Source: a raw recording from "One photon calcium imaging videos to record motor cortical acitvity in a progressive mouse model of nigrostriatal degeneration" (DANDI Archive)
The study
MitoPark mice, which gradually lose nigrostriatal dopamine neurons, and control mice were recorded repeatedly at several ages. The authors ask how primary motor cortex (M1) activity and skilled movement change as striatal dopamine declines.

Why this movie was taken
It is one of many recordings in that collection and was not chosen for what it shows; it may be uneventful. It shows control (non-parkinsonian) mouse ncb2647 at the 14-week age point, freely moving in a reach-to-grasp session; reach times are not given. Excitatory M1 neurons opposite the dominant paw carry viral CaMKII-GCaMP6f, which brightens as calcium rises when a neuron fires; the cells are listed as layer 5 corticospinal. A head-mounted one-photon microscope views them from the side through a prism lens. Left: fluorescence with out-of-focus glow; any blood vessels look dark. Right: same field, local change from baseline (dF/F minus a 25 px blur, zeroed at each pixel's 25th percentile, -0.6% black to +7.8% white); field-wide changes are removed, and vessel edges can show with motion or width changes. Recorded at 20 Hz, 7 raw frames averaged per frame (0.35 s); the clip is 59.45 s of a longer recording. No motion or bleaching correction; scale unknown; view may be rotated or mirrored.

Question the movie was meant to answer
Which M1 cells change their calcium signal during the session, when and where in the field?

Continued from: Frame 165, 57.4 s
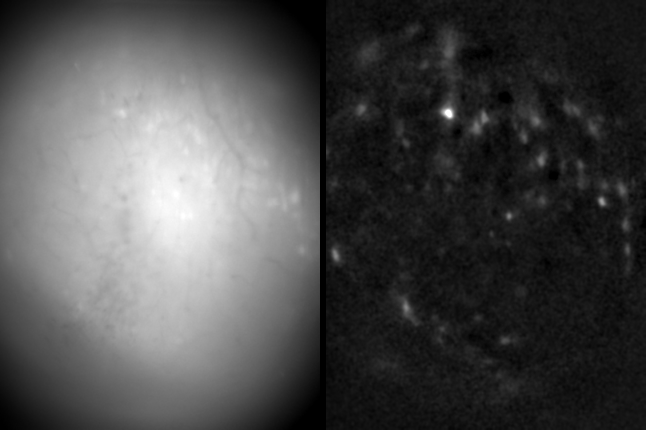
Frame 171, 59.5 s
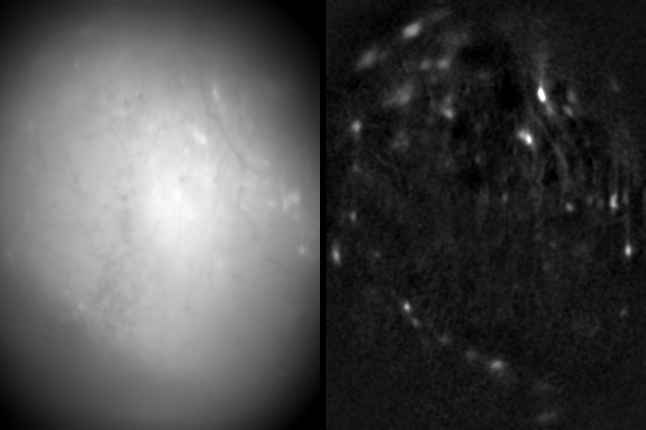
The corticospinal field completes the rerun: the order of recruitment from 57.7 to 59.5 s follows that from about 32.2 to 34.3 s. The upper neuron declines while the broad streak above it vanishes by 58.1 s, as thin dendrites often clear calcium first. A near-side neighbour fires at 57.7-58.4 s and fades, the upper-margin patches return, and the far near-side cell peaks around 58.1-58.4 s. The beaded line beyond it lights up again, with a more distant bead still bright at 59.5 s after the first has dimmed, favouring a row of cells over one neurite.

A cell on the near side of the vessel climbs to a peak at 58.4-58.8 s, stronger than in the earlier pass. An adjoining spot, the near-side member of the trio from 33.9 s, then overtakes it by 59.5 s. The upper cell beyond the vessel rises with it from 59.1 s and is intense at 59.5 s, also in the raw fluorescence; the trio's third member is only starting to rise.

About twenty of the cells and patches active in both passes peak in nearly the same order, some 25 s apart, while others join only one pass. A common input sequence, perhaps from a repeated behaviour, explains this better than independent firing. Beyond the vessel, the uncertain line now ends in a compact spot, bright from 58.4 s, so a soma and dendrite are more likely, though streaks from 58.8 s suggest motion.

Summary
Layer 5 corticospinal neurons integrate cortical and thalamic input and send motor commands to the spinal cord. In this control mouse their activity was sparse and constantly changing: cells or small groups fired for about one to several seconds, then gave way to others. The turnover was not random, because groups returned and one long sequence was rerun.

A near-side column and a far cell fired at 0 s and again at 5.2-5.9 s. One neuron dominated from 6.3 to about 9 s. A group along the upper vessel fired near 1.0, 9.4, 14, 33.9, 39.5, 45.5, 50.4 and 59.5 s, with changing membership. A central chain fired at about 11-12 and 15.4-16.8 s. An upper column and far cell fired at 44.4 and 52.1 s. From about 55 s the field retraced the order of 29-34 s. A neuron lit up with its probable apical dendrite at 20.3, 24.5 and 44.1 s. In other mice M1 pyramidal neurons fire in sequences locked to actions (PMC13149988), and corticospinal activity becomes temporally patterned as precise forelimb movement is learned (PMC10175564). A repeated behaviour could therefore drive these reruns, but without reach times that is a guess.

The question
The movie answers this largely. Compact spots at fixed places changed at distinct times: the column and far cell at 0 and 5.6 s, the upper-vessel group at the times above, a lower central cell at 25.2, 27.3-28.7 and 49.3 s, and a far near-side cell at 28.7, 32.5 and 58.1 s. Tissue shifts stayed small, and shifts without firing at 7.7 and 26.2 s show that displacement alone did not create the vessel-side signals. Round dark spots near 30-33 and 56-58 s lie on neurons active earlier, which had probably fallen quiet. Diffuse patches, margin signals and streaks are less secure. Some spots could be dendrites, so cells cannot be counted reliably. The movie cannot say which cells relate to reaching, or how dopamine matters.

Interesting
1. The sequence from about 29 to 34 s is rerun from about 55 to 59.5 s. Twenty-one cells or patches peak in nearly the same order, about 25 s apart, and frame-by-frame similarity is far above that of time-shuffled cells. Others fire in only one pass. Confidence in the repeat is high, in a movement cause low. Three other recordings, one from a MitoPark mouse, showed no such repeat in their minute. Aligning the full recording to video would test it.

2. The upper-vessel group recurs about eight times with variable members, usually with a small tissue shift. Confidence that it fires is fairly high, since aligning the frames leaves its signal unchanged. Single-cell traces and head-motion records could separate shared input from movement artefact.

3. Thin processes fade before their somata (20.3-21.3, 24.5-25.5 and 27.3-28.7 s), also in the raw fluorescence. Dendrites may clear calcium faster, or fall below detection. Confidence is fairly high that they are neurites and low on the cause. Two-photon imaging of sparsely labelled cells would test it.

